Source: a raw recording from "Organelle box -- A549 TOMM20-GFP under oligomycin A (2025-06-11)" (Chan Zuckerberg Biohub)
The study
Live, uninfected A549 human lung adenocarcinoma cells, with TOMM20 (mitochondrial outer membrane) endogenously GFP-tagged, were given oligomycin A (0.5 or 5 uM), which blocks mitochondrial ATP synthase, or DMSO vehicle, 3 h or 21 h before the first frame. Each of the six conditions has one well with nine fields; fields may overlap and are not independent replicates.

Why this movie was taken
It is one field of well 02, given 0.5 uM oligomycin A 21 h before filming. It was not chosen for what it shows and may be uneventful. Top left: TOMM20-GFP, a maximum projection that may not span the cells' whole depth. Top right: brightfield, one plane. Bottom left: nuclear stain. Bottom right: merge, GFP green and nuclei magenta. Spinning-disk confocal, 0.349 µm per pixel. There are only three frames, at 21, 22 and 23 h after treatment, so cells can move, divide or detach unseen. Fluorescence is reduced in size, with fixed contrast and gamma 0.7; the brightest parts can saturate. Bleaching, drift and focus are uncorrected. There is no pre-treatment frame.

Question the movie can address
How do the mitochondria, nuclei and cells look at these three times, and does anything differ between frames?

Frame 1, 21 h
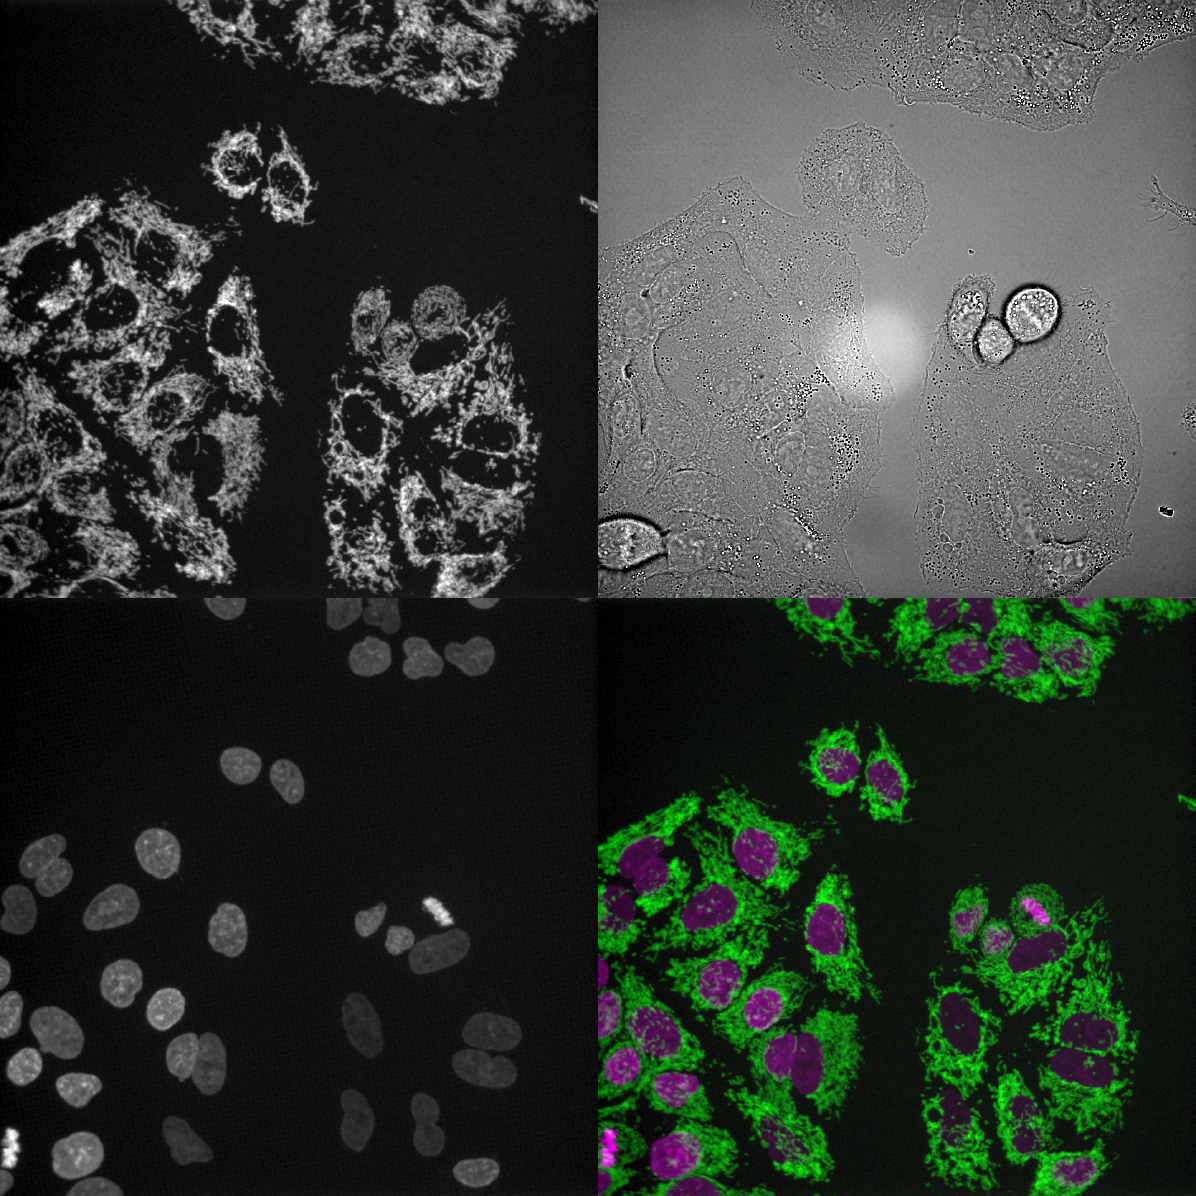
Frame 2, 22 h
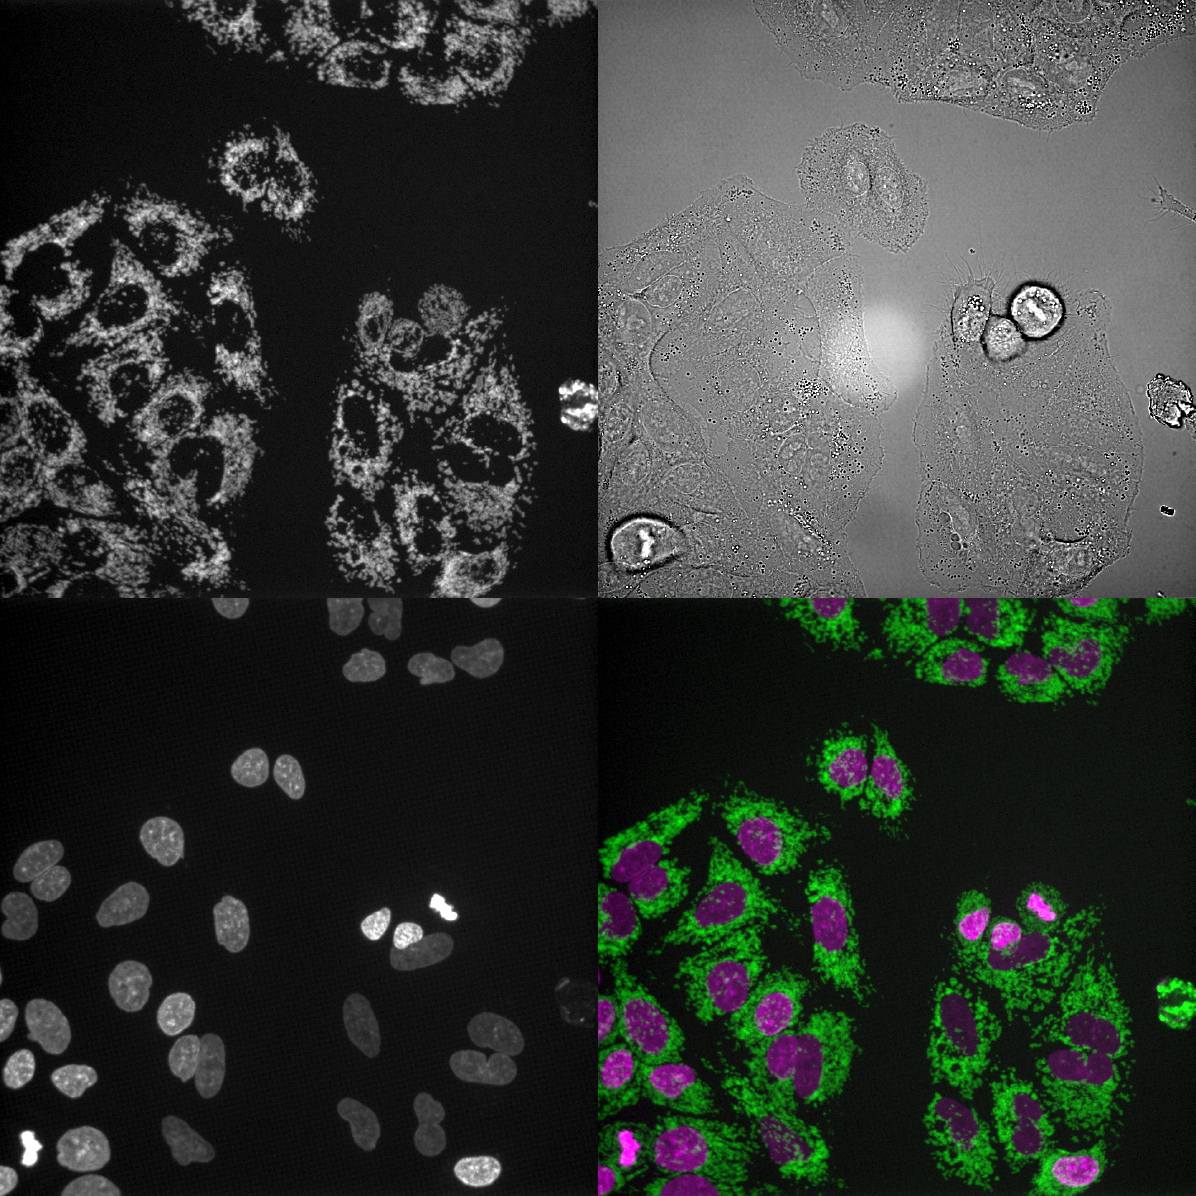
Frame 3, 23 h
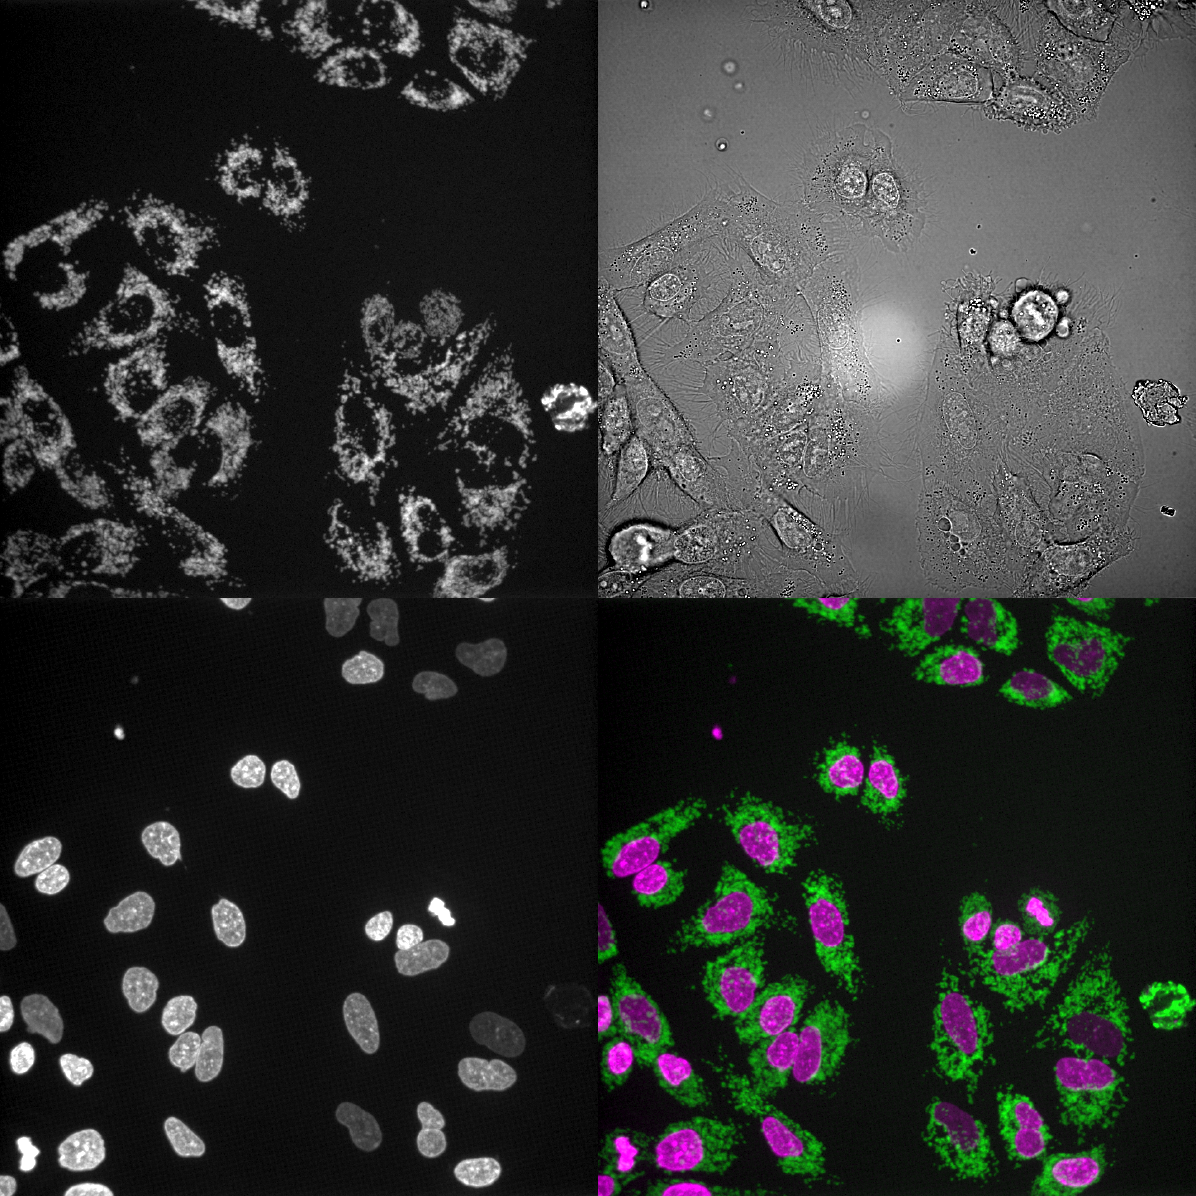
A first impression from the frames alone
Two cells keep chromosomes on a plate for two hours, and only one develops large blebs. Seen: both rounded cells have condensed plate-like chromosomes at 21, 22 and 23 h in nearly unchanged positions; at 23 h the right-island cell is ringed by large blebs while the left-edge cell is still smooth. Known: metaphase usually lasts well under an hour, and both anaphase onset and cortical tension need ATP and an intact spindle. Inference: a mitotic delay or arrest, with cortical failure coming later and not in step between cells. Energy shortage, light damage and dye-DNA binding could each cause it. Hourly gaps leave cell identity unproven.

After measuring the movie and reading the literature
Three dividing cells stall; cause not separable
In one oligomycin-treated well, two cells kept their chromosomes lined up in three hourly pictures and a third, already splitting, kept its chromosomes condensed, whereas the single dividing cell in an untreated field finished within an hour; with so few cells, the drug cannot be told apart from damage by light and DNA dye.

No test available here can assign a cause. The evidence is three stalled mitoses of three in one oligomycin well against none of one in one DMSO well, and hourly pictures with unrecorded light and dye doses.

What the first reader saw is there. Two rounded cells, one on the right island and one at the lower left edge, carry condensed plates at 21, 22 and 23 h. Length and axis hardly change. From 22 to 23 h each silhouette matches itself at 0.91-0.94, against at most 0.77 between the cells; the 21-22 h match does not discriminate, so identity there rests on position and neighbours. The plates also show in single-plane brightfield, so projection or stain saturation did not make them. Blebs ring the island cell at 23 h and are absent from the left cell.

The same inspection does find a normal division: the one DMSO plate at 21 h is two flat, decondensed daughters at 22 h. A second field of the oligomycin well adds one cell already past anaphase onset at 21 h. Its furrow closes by 22 h, yet both chromosome masses stay compact at 22 and 23 h, and blebs follow. Stalling is therefore not confined to metaphase, and a spindle checkpoint alone does not fit this third cell.

Imaging stress is my leading reading, narrowly. Stalled mitoses held more total dye at the first frame than the dividing DMSO plate (252, 344 and 323 against 150), and DMSO 3 h interphase cells also round and bleb late. Several measurements go against it, or against a link from drug to dye. DMSO 21 h divided, presumably under the same light. The two plates are not unusually stained for their own field. The DMSO plate's value is an undercount, since its daughters total 228. Integrated dye rises 2.1-fold in DMSO 3 h too, about as in the oligomycin fields (1.45-2.1), so the rise does not follow the drug.

In print, oligomycin at 1 uM barely affected mitosis in blood-cell lines, light lengthens mitosis, and SiR-DNA disturbs anaphase without changing mitotic duration. None settles A549 cells after 21 h of drug.

The reader's mitotic delay is thus supported as a description for these cells. Energy shortage is neither shown nor excluded. Cortical failure as a step following mitotic arrest is not supported, because blebbing is wider than mitosis and wider than the drug. Dye-free, low-light filming every five minutes in replicate DMSO and oligomycin wells would decide.

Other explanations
(a) Oligomycin itself slows anaphase onset and mitotic exit: about 35%. For: stalling seen only in an oligomycin well, 3 of 3; fits both stages. Against: 1 uM oligomycin hardly affected mitotic entry or exit in L1210, similar in BaF3 and DT40 (different cells, short treatment); no evident pile-up of mitotic cells after 21 h (two in a field with some 30 segmented nuclei, one dividing pair in the other; a rough count).
(b) Spindle-checkpoint arrest: about 8%. Fits two plates, not the post-anaphase cell.
(c) Chance slow or dying mitoses: about 10%. Not excludable with four mitoses.
(d) Different cells at each hour: about 2%.
Drug-raised dye retention as a bridge between drug and light is weakened: integrated dye also rises 2.1-fold in DMSO 3 h (11 linked nuclei), as in oligomycin fields (2.1, 1.45, 2.0, 1.9; 9-16 nuclei each), and only DMSO 21 h stays flat (0.97, 14 nuclei). The rise therefore does not follow the drug cleanly. Shrinking, rounding nuclei add to the grey-level rise.
Blebs: general late damage; a mitosis-specific cortical failure is not supported, since DMSO 3 h interphase cells also round and bleb.

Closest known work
Nearest: PMC7536222 (opened at passages): 1 uM oligomycin in L1210, with BaF3 and DT40; cells still went through mitosis. Same drug; differs in cell type, treatment length and outcome.
PMC12738901 (opened at passages): 385 nm light delays mitosis dose-dependently in CHO; also HeLa. Differs: no oligomycin.
PMC10620154 (opened at passages): 488 nm light prolongs mitosis, especially alignment. Differs: plates here already aligned.
PMC10509460 (opened at passages): SiR-DNA with light gives anaphase bridges, but mitotic duration was unchanged. Differs: far-red dye; here duration is what changed.
PMC11468280 (opened at passages): Hoechst at 57 nM; abstract says it significantly inhibits proliferation while a later passage calls the reduction insignificant. No mitotic staging.
PMC3206937 (opened at passages): glycolysis block stops Hoechst exclusion. Differs: not oligomycin.
PMC2928297 (abstract only): laser damage in anaphase inhibits cytokinesis. Differs: furrow closed here.
Left as new: only the description of three stalled mitoses, one post-anaphase, in a 21 h oligomycin A549 well.

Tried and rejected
My first reading, that dye rise marks the oligomycin wells, did not survive integrating the signal: DMSO 3 h rises as much. Grey-level comparison of plates (180-203 against 116) was replaced by integrated dye. Brightness-based mitosis detection returned mainly clipped or bright nuclei, so mitoses were scored by eye. Plate width rejected for saturation. Frame 1-2 silhouette matching uninformative. Radial profiles not specific for blebs. Searches for A549 mitosis duration and for oligomycin with A549 mitosis gave nothing usable.

